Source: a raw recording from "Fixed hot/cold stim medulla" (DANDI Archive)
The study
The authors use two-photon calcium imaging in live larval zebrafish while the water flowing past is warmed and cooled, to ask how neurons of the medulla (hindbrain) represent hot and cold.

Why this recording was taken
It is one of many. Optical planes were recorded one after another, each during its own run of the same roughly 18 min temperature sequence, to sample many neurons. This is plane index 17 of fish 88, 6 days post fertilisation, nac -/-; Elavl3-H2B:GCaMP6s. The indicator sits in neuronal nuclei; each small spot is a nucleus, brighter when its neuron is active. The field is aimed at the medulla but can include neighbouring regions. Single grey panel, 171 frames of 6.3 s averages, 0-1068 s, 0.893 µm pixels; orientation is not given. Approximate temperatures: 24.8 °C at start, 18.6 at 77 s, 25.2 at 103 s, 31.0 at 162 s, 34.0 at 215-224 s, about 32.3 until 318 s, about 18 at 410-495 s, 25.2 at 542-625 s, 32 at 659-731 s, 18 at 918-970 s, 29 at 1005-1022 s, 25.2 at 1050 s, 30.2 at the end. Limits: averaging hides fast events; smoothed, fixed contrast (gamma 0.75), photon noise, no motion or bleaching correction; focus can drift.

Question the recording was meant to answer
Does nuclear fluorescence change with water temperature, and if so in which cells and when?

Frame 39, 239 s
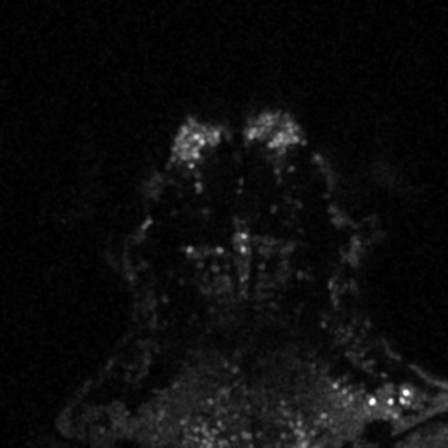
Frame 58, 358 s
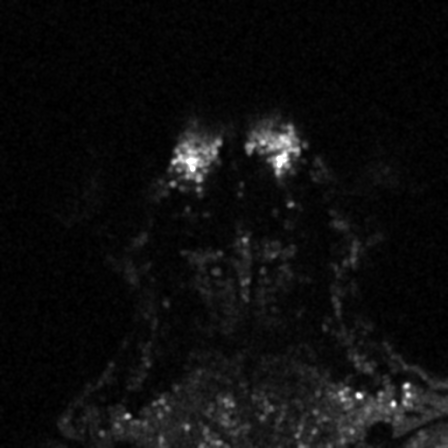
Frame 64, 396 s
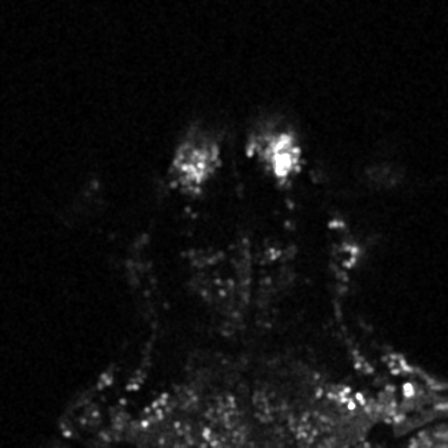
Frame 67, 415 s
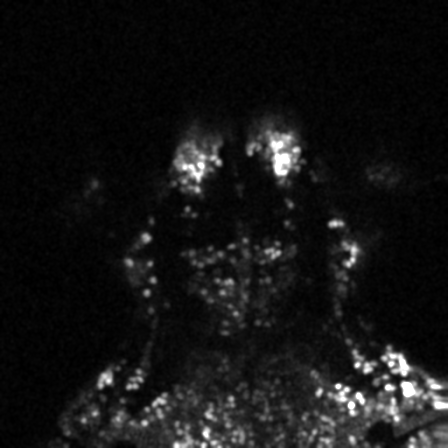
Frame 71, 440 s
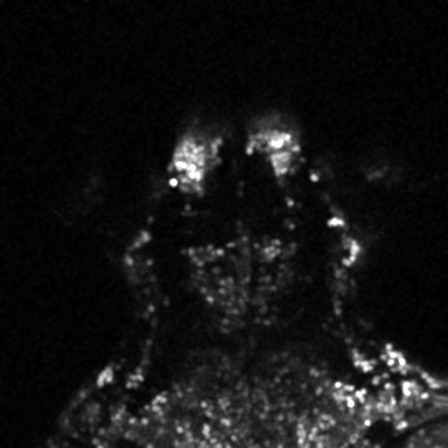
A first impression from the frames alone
The heat-onset site is also bright in early deep cold. Seen: nuclei at nearly the same place in the patch are bright at 207-220 and 647-666 s in fast warming, and also at 396-427 s in cold and in the 930 s burst, but faint on warm and neutral holds. Inference: if these are the same cells, they signal strong temperature change, salience or a motor attempt regardless of sign, rather than heat. A shared arousal or premotor role would also explain the silence at 31 °C at 162 s. A slide of a few micrometres could instead place different cells there.

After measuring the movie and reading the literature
Heat and cold mainly light neighbouring brain cells
A small spot in one larval zebrafish's brain glows in hot and in very cold water; the brightest cells are mostly different neighbours 4-8 µm apart, though one of three heat cells may also glow in the deepest cold.

What cannot be settled comes first. The movie has one plane, so depth is unmeasured, and no tail recording, so a motor or arousal cause is untested.

A small patch of nuclei left of the midline brightens in heat (207-220 s, 647-666 s) and in deep cold (396-434 s, 917-950 s). The first reader asked whether the same neurons signal both.

The brightest cells differ. Heat lights three nuclei in an oblique row, which return within about 0.7 pixel. Deep cold mainly lights others, 4-8 µm away, two of them (C2, C3) strongly in both events. Other structures matched between the states moved by less than a pixel. No slide aligns the heat triplet with the cold cells better than rotated triplets, whereas the second heat event aligns to 0.54 pixel. In the first cooling and at 396-402 s, 0 of 3 heat sites respond while cold cells do. Artificially added copies of the heat triplet were recovered in those frames down to 10%, so a focused response would have been seen.

Other measurements go against a clean split. In the second cold burst 3 of 3 heat sites rise above noise. For two of them, neighbour light may explain it, since the signal shrinks with a wider nucleus model, though not to zero. For the third, H1, leakage alone fails: neighbours are bright at times when H1 is dark, and H1 is bright when one of them is dim. It appears in 2 of 2 deep colds, 1-1.5 pixels below its heat position, and the tissue is itself about half a pixel lower then. H1 may therefore respond to both extremes. It is silent in the shorter first cooling, so it is not a general detector of temperature change, and a nucleus at another depth could still mimic it.

Could processing produce this? The tissue slides by up to about 5 pixels, but at matched slide and 25 °C the heat cells are dark. Smoothing (1.3 px) and 6.3 s averaging blur adjacent nuclei and hide fast order, which can make neighbours look like one cell; depth change could swap cells.

Coincident heat and cold spots were 0 of 80 in three other planes of this fish, which is not clearly below chance, 2 of 15 and 4 of 37 in two planes of another; only the last clearly exceeds chance.

Intermixed warm and cool neurons, some tuned to both, are known in mouse cortex (PMC9946826). No paper from this dataset was found. What is left is one patch in one fish, mostly a caution against matching cells by eye, with H1 as a candidate for a fast volume with tail recording.

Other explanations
1) H1 (1 of 3) responds to heat and to deepest cold, alongside the main reading: about 0.45. For: appears in 2 of 2 deep colds; fitted 1-1.5 px below H1 (sigma 2.0-2.3), while local anatomy is itself 0.4-0.6 px lower in those frames. Leakage alone fails: at 402 s C2 is 77 and H1 0; at 434 s C6 is 75 and H1 -2; at 924 s C6 is 26 and H1 76. Against: silent in first cooling and at 396-402 s; at sigma 2.6 the frames 66-69 fit moves to (223.5,280.5), about 2.8 px away; H1 covaries with C2 (r 0.78); a different nucleus at another depth remains possible.
2) All three are salience, arousal or premotor cells: about 0.1. For: 3 of 3 rise together at 917-936 s. Against: 0 of 3 in first cooling and late cold, and only H1 clearly at 408-427 s. Motor cause untested.
3) Focus change hides heat cells in early cold or brings other cells in: about 0.35 as a contribution. Not excluded.
4) H2 and H3 burst signals are neighbour light: about 0.5. They fall with a wider kernel but stay above hold noise.
5) Saturation or noise: below 0.02.

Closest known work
Nearest opened: PMC9946826 (passages), mouse posterior insular cortex, salt-and-pepper thermal neurons: 470 responded to cooling, 401 to warming, 125 to both. Same: intermixed cells, a minority responding to both. Differs: mouse cortex, 2 s paw stimuli. Left as new: only the example in one patch of one zebrafish plane, with one candidate dual nucleus.
PMC10624821 (opened, passages): Drosophila TPN-III and TLHON neurons respond to onset of heating or cooling. Same: the class proposed by the reader. Differs: fly; H1 was silent in the first cooling.
PMC8374708 (not opened): mammalian lamina I projection neurons and natural cutaneous stimuli; possible relevance only.
PMC6078794 (from memory; not in the open collection): an untested lead.

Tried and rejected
Disc traces gave H1 89 and H2 42 at 930 s but mix neighbours; replaced by unmixing. First population count flagged H1 and (194,398); the peak test kept (195,398) at 1.7 px, borderline, and missed H1 beside brighter C2, so it undercounts dual cells. Its repeat rates: cold to cold 50-76%, heat to heat 28-53%, so heat sensitivity is modest. Corrected from my first version: landmark motion had not been measured in deep cold (now is); 'above chance in 2 of 5 movies' is clear in 1; H1 is no longer explained by leakage alone; C2 and C3 also show some heat signal (38 and 32 in heat1, 11 and 17 in heat2), which may be spill from H1-H3 or weak response, not separated.

